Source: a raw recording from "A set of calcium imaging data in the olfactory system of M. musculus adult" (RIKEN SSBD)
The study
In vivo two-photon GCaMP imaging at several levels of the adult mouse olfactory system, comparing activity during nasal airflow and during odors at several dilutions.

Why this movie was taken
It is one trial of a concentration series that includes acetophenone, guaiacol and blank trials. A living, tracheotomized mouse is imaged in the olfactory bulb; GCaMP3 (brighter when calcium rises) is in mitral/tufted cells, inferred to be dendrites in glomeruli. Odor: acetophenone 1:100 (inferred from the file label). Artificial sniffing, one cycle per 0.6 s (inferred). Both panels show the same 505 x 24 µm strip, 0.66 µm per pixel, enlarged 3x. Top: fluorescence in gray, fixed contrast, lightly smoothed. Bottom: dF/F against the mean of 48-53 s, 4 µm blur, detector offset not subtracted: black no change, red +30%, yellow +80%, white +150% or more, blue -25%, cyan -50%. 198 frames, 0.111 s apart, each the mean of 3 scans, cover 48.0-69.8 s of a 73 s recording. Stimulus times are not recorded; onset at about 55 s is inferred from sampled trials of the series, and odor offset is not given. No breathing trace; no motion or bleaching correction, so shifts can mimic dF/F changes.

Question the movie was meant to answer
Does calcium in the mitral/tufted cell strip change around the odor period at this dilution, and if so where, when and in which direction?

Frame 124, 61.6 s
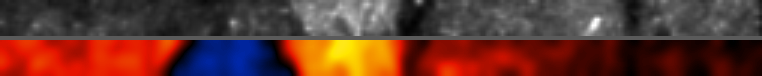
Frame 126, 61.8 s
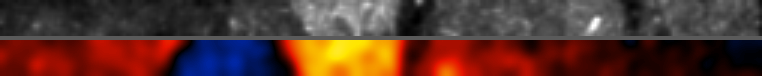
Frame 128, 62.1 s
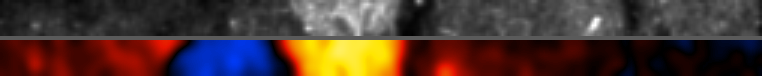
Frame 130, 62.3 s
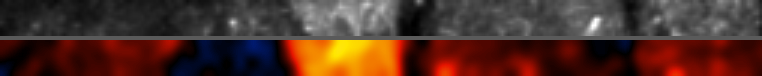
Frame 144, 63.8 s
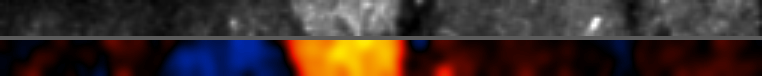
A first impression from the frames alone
After the odor response, one glomerulus-sized group runs about half a sniff out of step with its neighbour and does not return. Seen and measured in the notes: before 54.8 s the two groups rippled within about 0.05 s of each other. From about 61.4 s the first group's highs move earlier, and from 62.1 s to the end it is high when its neighbour is low (62.1 versus 62.3 s, 63.8 versus 64.2 s, 67.7 versus 68.0 versus 68.3 s). The neighbour is back on the pre-odor beat, so the first group is the one that moved. The reversal persists when its mean calcium is almost at baseline. Inference: odor kept in the nasal lining could build up between sniffs and be washed off by each clean sniff, so the sniff becomes a trough of drive. Alternatively, interneurons driven by the neighbours at the sniff peak could now inhibit this group, or its own airflow input may be desensitized and unmask that inhibition. A timing change that outlasts the amplitude response is a kind of after-effect that the notes leave unexplained.

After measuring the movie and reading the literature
After an odor, one glomerulus flips sniff timing
In one mouse, after either of the two strongest of three acetophenone doses ended, one odor-excited spot in the olfactory bulb kept pulsing with each artificial sniff but was high when its neighbour was low; it did not reverse at the weakest dose, after a different odor or without odor.

First, what is missing. No test of cause could be run: the movies have no sniff trigger, airflow pause, sensory-axon signal or drug. There is one mouse, one field and one trial per condition, and dose falls with file number, so dose and trial order cannot be separated.

What is seen is solid. Before odor all groups ripple with the artificial sniff, and the later-excited group E leads its neighbour S by about 50 ms. After acetophenone 1:100, E is reversed in 11 of 11 cycles while S keeps its own clock within 9 ms. The first reader's observation is right, except that E's phase began to advance at odor onset.

Across five movies, reversal occurs in 3 of 25 group-trials: E after 1:100 (11 of 11 cycles), E after 1:300 (10 of 11) and R after guaiacol (11 of 11). The other 22 give 1 of 242 cycles; pre-odor cycles 0 of 250. E only part-shifts at 1:2700 (-110 then -69 ms, none reversed) and not in the blank.

Could processing produce it? Each frame averages three scans (0.11 s), about 5.4 frames per cycle; this blurs but cannot reverse one group while its neighbour in the same frames keeps time. Contrast is fixed within a movie. The excerpt starts at 48 s and ends at 69.8 s, so recovery within the trial is not seen. The reversed phase fills 12 of 12 sub-strips of E in both reversing trials, and motion and saturation are negligible.

Mechanism is inferred and divided. A lingering excitation interrupted by each clean sniff is my favourite at about 50%, by retained odor or inhibition: in 1:300 the ripple fades with fluorescence to almost nothing. But in 1:100 the ripple stays 9-11% of fluorescence, the same depth as before odor, as a plain reversal of timing would give; I give that about 25%. At 1:2700 ripple and fluorescence are unrelated (r 0.11). Neither strong excitation nor a tail suffices. I withdraw the argument from the amplitude dip at odor-off, because a simulated abrupt switch makes the same dip.

The nearest opened paper, PMC13066794, reports inverted post-odor amplitude patterns; what is left as new is reversal of sniff phase in single groups. The likely source (Iwata 2017, Neuron) could not be opened and may plot these traces. Pausing airflow after odor while imaging sensory axons would decide: retained odor predicts a rise in both; bulb inhibition predicts no reversal in the axons.

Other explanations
1. True timing after-effect independent of residual excitation (first reader's framing): about 25%. For: 1:100 keeps its pre-odor relative depth, 9-11% of F, with phase reversed to the end (call 32G). Against: in 1:300 the ripple almost vanishes once F reaches its floor.
2. Desensitized input only unmasking inhibition: about 10%. For: F ends below pre-odor level in 1:300 and 1:2700; in 1:2700 the added vector is only 0.92 and 0.75 of the pre-odor ripple, so partial loss could explain most of that trial. Against: in 1:100 and 1:300 the added vector is 2.92 and 1.75 times the pre-odor ripple (call 32B), more than mere loss; inhibition would have to be strong.
3. Odor arriving late from tubing dead space, or a flow change: about 10%. A global flow change is unlikely because S keeps its clock to 2-10 ms. A dead-space pulse is not excluded and mimics (a).
4. Motion, bleed, detector undershoot, saturation, averaging: about 5%. Phase is uniform in 12 of 12 sub-strips in both reversing E trials (call 32C), displacement is negligible, and before odor E and S were in phase with the same S ripple.
5. Phase advance during odor continuing: -51 to -134 ms is seen; my earlier argument against a simple continuation (amplitude dip, opposite rotation of R) fails the synthetic test (call 32D) and is withdrawn. Not excluded as part of the sequence.

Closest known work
Nearest opened: PMC13066794 (passages by keyword). Mouse glomerular and locust post-odor activity forms a long-lasting inverted 'afterimage'. Same: mitral/tufted dendrite calcium, seconds after odor. Differs: inversion of ensemble amplitude; the passages read report no sniff-phase reversal. LEFT AS NEW: sniff-cycle phase reversal of single groups after odor, in 3 of 25 group-trials. It cites Patterson 2013 (odor afterimage), not opened.
Others, passages read by keyword:
- PMC7378796 (opened): odor advances putative mitral cell phase; inhalation-linked hyperpolarization in tufted cells. Same: phase advance during odor. Differs: not after odor.
- PMC8059884 (opened): glutamate increases that return slowly after odor offset. Same: a tail. Differs: no post-odor phase in the passages read.
- PMC3610170 (opened): sniff-triggered mitral/tufted transients, adaptation; no post-odor phase found.
- PMC6882960 (opened): phase shifts in anterior olfactory nucleus, explained by rebound; a different area.
- PMC3432043 and PMC4585128 (opened): keyword searches found nothing.
- PMC5179112 (abstract only): airflow-locked excitation then inhibition in mitral cells without odor.

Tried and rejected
MEASUREMENTS AGAINST MY READING
- 1:2700: 0 of 11 cycles reversed though E was strongly excited (+111%); ripple unrelated to F (r 0.11); added vector 0.92 and 0.75 of the pre-odor ripple.
- 1:100: ripple/F constant (0.09-0.11), which does not need a separate decaying tail (call 32G).
- Strong response suffices: rejected. L at 1:100 (+297%) and S in guaiacol (+79%) do not reverse.
- Tail predicts reversal: only loosely. L in guaiacol, +136% tail, shifts 73 ms; E at 1:2700 shifts -111 ms without a tail. Tail versus |shift| rho 0.52, odor response versus |shift| rho 0.60, 25 non-independent group-trials.
- One fixed added phase for all groups: rejected. E 278-292 ms, R 256±18 ms, L and M in guaiacol 190-200 ms.
- Amplitude minimum at odor-off and opposite rotation of R as evidence for a gradual vector sum: withdrawn, an abrupt switch gives the same (call 32D).
- Raw cross-movie amplitudes 56, 49, 27: replaced, since contrast scale differs (clearly in the blank, call 32B).
ARTEFACTS REJECTED: different frequency (32F), motion and saturation, trial drift (blank flat).
NOT RUN: other trials or mice, whole 73 s recording, unaveraged scans.

